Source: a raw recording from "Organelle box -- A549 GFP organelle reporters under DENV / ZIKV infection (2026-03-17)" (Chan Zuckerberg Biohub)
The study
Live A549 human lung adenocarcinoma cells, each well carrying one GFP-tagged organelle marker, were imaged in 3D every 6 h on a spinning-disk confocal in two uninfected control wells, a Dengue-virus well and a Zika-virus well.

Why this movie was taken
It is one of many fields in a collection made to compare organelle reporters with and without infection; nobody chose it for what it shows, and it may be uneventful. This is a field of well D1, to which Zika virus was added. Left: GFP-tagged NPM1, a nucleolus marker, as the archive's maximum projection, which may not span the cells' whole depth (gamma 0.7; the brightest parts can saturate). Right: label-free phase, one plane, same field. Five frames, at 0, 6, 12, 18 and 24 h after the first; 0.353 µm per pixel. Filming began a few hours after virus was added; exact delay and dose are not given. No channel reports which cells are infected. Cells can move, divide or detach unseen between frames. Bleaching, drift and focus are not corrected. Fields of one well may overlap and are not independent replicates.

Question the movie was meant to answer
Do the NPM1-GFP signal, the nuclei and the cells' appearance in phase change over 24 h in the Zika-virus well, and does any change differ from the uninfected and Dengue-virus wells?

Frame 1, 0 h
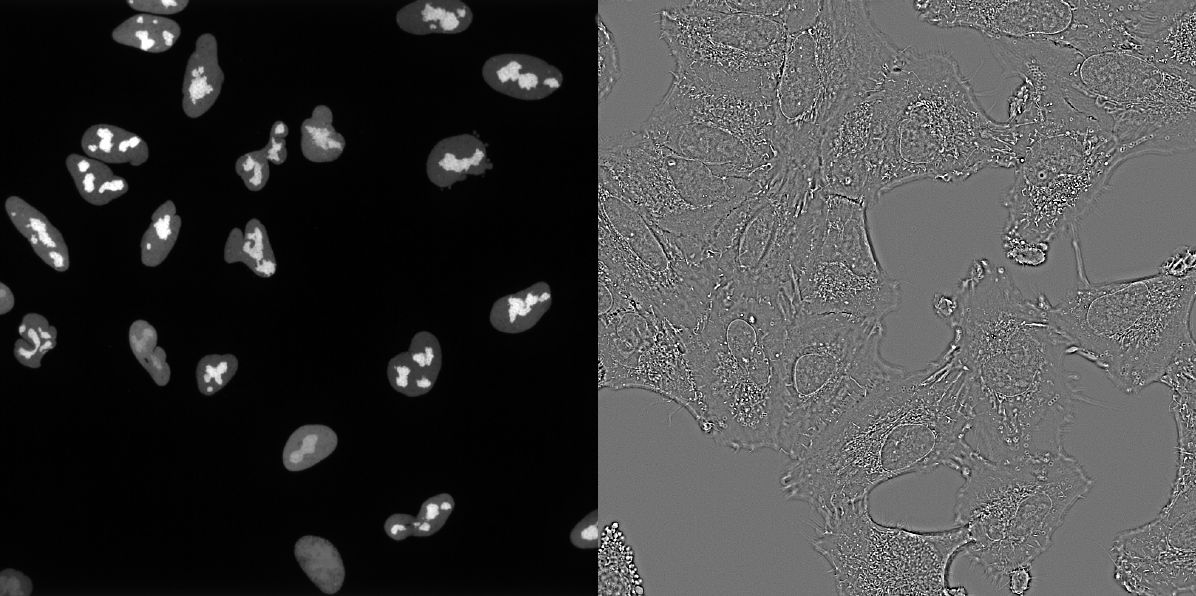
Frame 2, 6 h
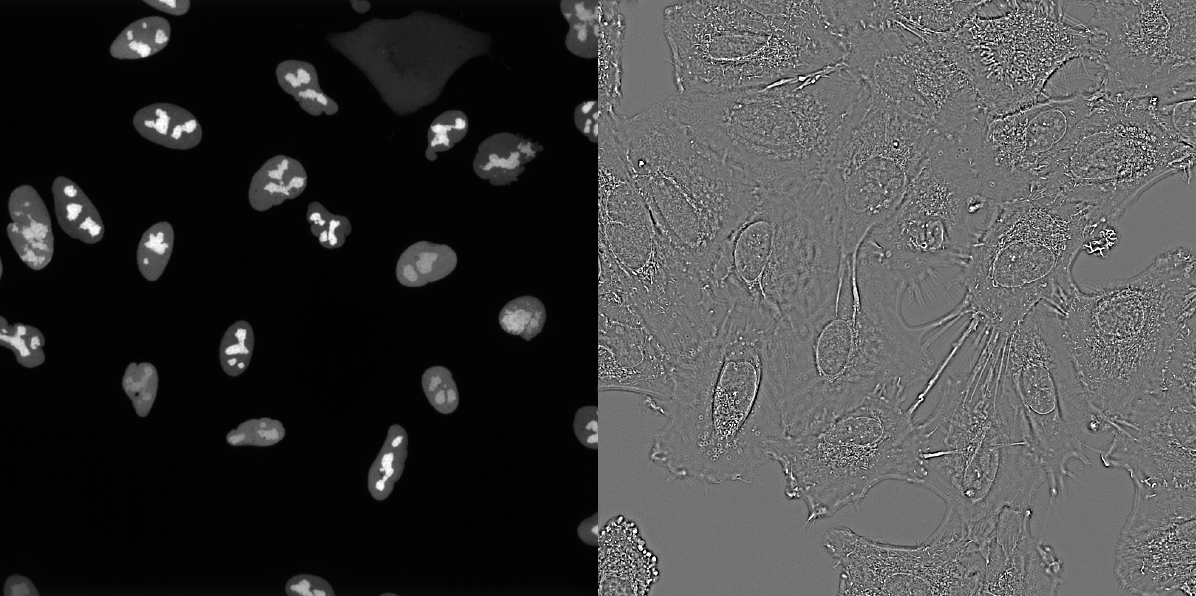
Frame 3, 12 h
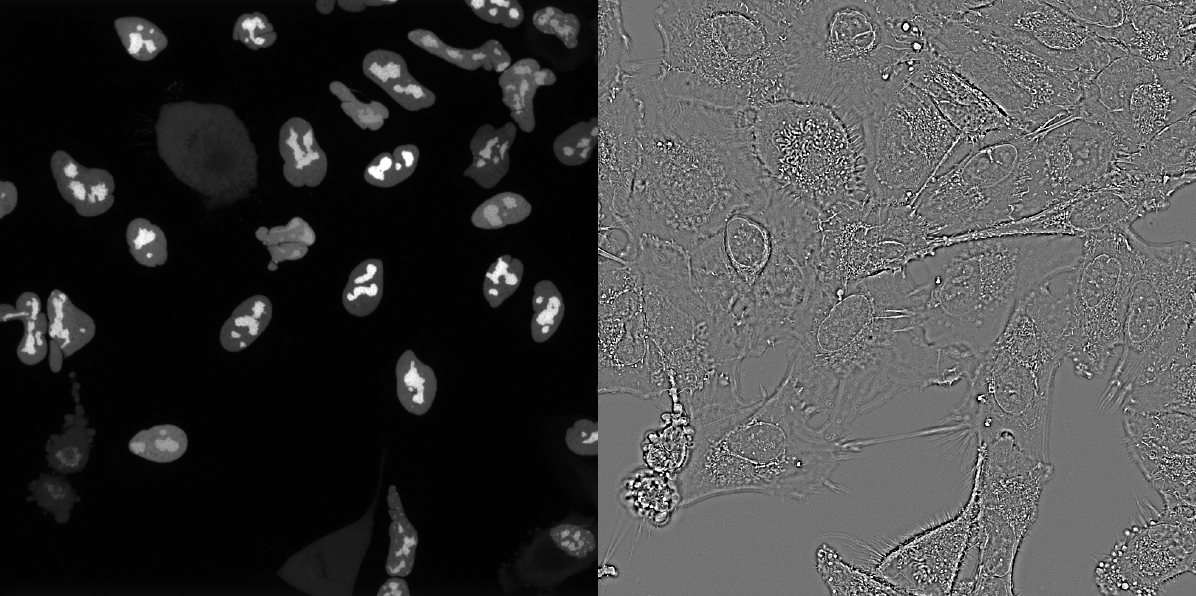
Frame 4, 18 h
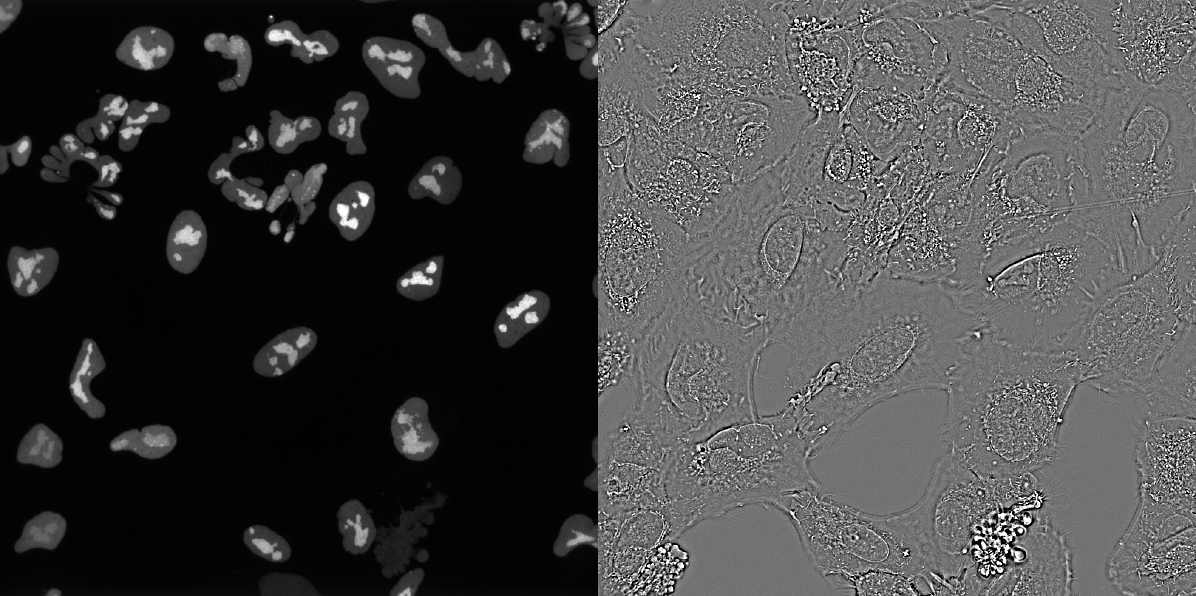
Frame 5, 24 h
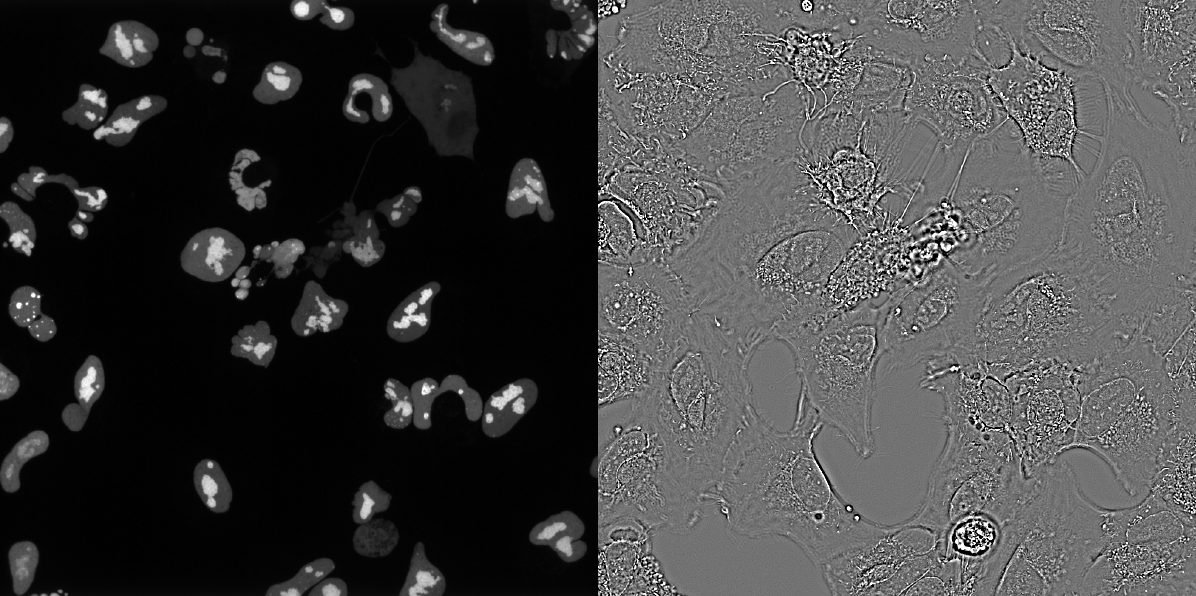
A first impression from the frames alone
Loss of nucleolar contrast, rather than lobing itself, may mark the misshapen cells that go on to collapse. Seen: at 18 h the hook-shaped nucleus and the threaded fragments hold mostly diffuse NPM1. At 24 h a contracted spiky cell with dim round nuclear fragments lies about where the hook was, and small NPM1-bearing spheres lie near the earlier threaded pieces, beside a blebbing cell. The other contracted cell has a C-shaped nucleus with diffuse NPM1. The arc and the corner rosette, which keep dense nucleoli, still hold lobes at 24 h. Inference: deformation may be tolerated until nucleolar organisation fails, so NPM1 contrast could predict fate. Identity across 6 h is by position only and the cases are few.

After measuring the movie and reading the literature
Faint nucleoli: not a proven death sign
Misshapen nuclei with faint nucleoli do sit near collapsing cells in this Zika-virus field, but cells could not be followed between frames, faint nucleoli were at least as common in uninfected cells, and too few misshapen nuclei (4 faint, 28 bright) could be checked 6 hours later to say that faintness predicts death.

What could not be tested comes first: no cell can be followed with certainty over 6 h, and there is no death or virus reporter. The reader's prediction therefore has no direct test here. A position-only substitute gave no support: rough phase 6 h later at 2/4 lobed diffuse and 13/28 lobed dense nuclei in Zika fields.

The described forms are real. At 18 h the hook and threads have low nucleolar contrast (2.15, 2.5) beside two dense arcs (5.6, 5.9). At 24 h there are dim spheres and a diffuse C-shaped nucleus, each in a contracted cell, and a blebbing cell near the threads.

The links are not. The C nucleus sits where the dense central arc was, yet its total GFP (359) matches the hook (363), not the arc (476). The dim spheres hold only 106. The threads barely change. Two diffuse lobed nuclei already existed at 12 h, so contrast was not seen to fall.

Low contrast is common without virus: 36/154 uninfected, 15/103 Dengue and 26/224 Zika nucleus-frames, with two modes in each condition. Low nuclei recur nearby 6 h later more than chance (27/59 v 8.8), clearly in Dengue and uninfected, weakly in Zika (5/22). One uninfected lobed cluster stays low and spread from 12 to 24 h. A stable cell state is inferred; its cause is untested.

Results against this reading: in Zika, rough phase coincides with low contrast in the same frame (6/26 v 14/198), and intermediate contrast is commoner (15/224 v 1/154 uninfected). In uninfected fields rough phase 6 h later is commoner near low nuclei (10/25 v 18/83). In ZIKV_7 a dense lobed nucleus at 12 h is replaced by spheres at 18 h and debris at 24 h, consistent with late dispersal. So NPM1 may spread as cells collapse; earlier warning is unproven.

Could the data handling produce this? The maximum projection can overlay lobes, mix nucleoli with nucleoplasm in thick or contracted cells and so lower contrast; it may also miss depth. Gamma, resizing and 8-bit video alter ratios, though saturation is slight (<0.2%). Dense and diffuse nuclei in one frame argue against a global display effect, but projection could contribute to low contrast in contracted cells. Six-hour sampling is the main reason identity fails. Counts are repeated nucleus-frames from four wells, with one Zika well, so no infection effect is claimed.

No paper accompanies the data. The nearest opened paper, PMC5709411, already links Zika, reduced nucleolar NPM1 and apoptosis in neural cells. Only the fate-sorting idea would be new, and it remains unsupported.

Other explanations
Several can hold together, so chances do not sum to 100%.
1. True NPM1 dispersal during or just before collapse in at least one cell (about 45%). For: rough phase with low contrast in the same frame and more intermediate contrast in Zika; ZIKV_7, one case: dense lobed nucleus (4.74) at 12 h, spheres at 18 h (largest 1.13, others up to 3.6) with phase still moderate (SD 40.3, 75th percentile), debris without NPM1-GFP at 24 h. Against: identity by position; that nucleus was dense up to 6 h before.
2. The dense central arc became the C cell, NPM1 spreading only around contraction (about 35%). For: position and concavity. Against: GFP 476 v 359.
3. The hook became the C cell and the dim spheres came from another cell (about 35%). For: GFP 363 v 359, similar contrast. Against: about 44 µm of movement.
4. The reader's claim, low contrast predicts death among lobed nuclei (about 12%). For: hook position, same-frame association. Against: lobed low 2/4 v lobed high 13/28 with rough phase 6 h later, the ZIKV_7 case, persisting lobed low nuclei in uninfected cells.
5. Zika-specific nucleolar stress (about 15%). For: PMC5709411, intermediate contrast. Against: low class 26/224 in Zika v 36/154 uninfected; no viral marker; one Zika well.
6. Projection, display or segmentation artefact as the main cause (about 5%); see full report.

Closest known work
Nearest opened: PMC5709411 (passages). Zika lowers nucleoplasm-normalised nucleolar NPM1 by about 40% in infected rat neural progenitors with uncondensed chromatin; in neurons, capsid-linked nucleolar stress goes with apoptosis. Same: NPM1 loss from nucleoli linked to Zika and death. Differs: fixed neural cells with a viral marker, no lobed nuclei, no A549, no individual fate. Left as new: only the untested idea that contrast sorts lobed nuclei by fate, which this movie does not support.
PMC5133708 (opened at passages): NPM1 moves to the nucleoplasm under many stresses, with live EGFP-NPM1. Differs: drugs and oxidant, no lobing or viral fate.
PMC13288479 (opened at passages): West Nile and Zika induce clustered replication vesicles and aggresomes in A549; my word search found nothing on nuclear lobing.
Not opened: PMC11312075 (review of NPM1 in stress) and PMC7349056 (RIG-I and Zika death in A549).
No paper found using NPM1 contrast to predict fate of lobed nuclei; titles and abstracts only.

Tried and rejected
Whole-frame phase correlation to link frames: inconsistent shifts. Integrated GFP as identity: contradicted position, kept only to show ambiguity. Low-threshold segmentation merges arc with threads at 18 h and threads with a neighbour at 24 h, so boxes and a hand-set split were used. Phase roughness as a collapse measure found all five visible contracted, blebbing or debris cells tested (57.9-76.5, above the 95th percentile 51.3), but its 6 h version takes a maximum over a neighbourhood, so it also picks up neighbours and rises with crowding; 18/83 ordinary uninfected nuclei exceed the threshold. It cannot stand for death. Label shuffling tests class clustering in place, not identity; sister nuclei and stable patches would also give it. My earlier reading that low contrast is simply unrelated to death was dropped as too strong.

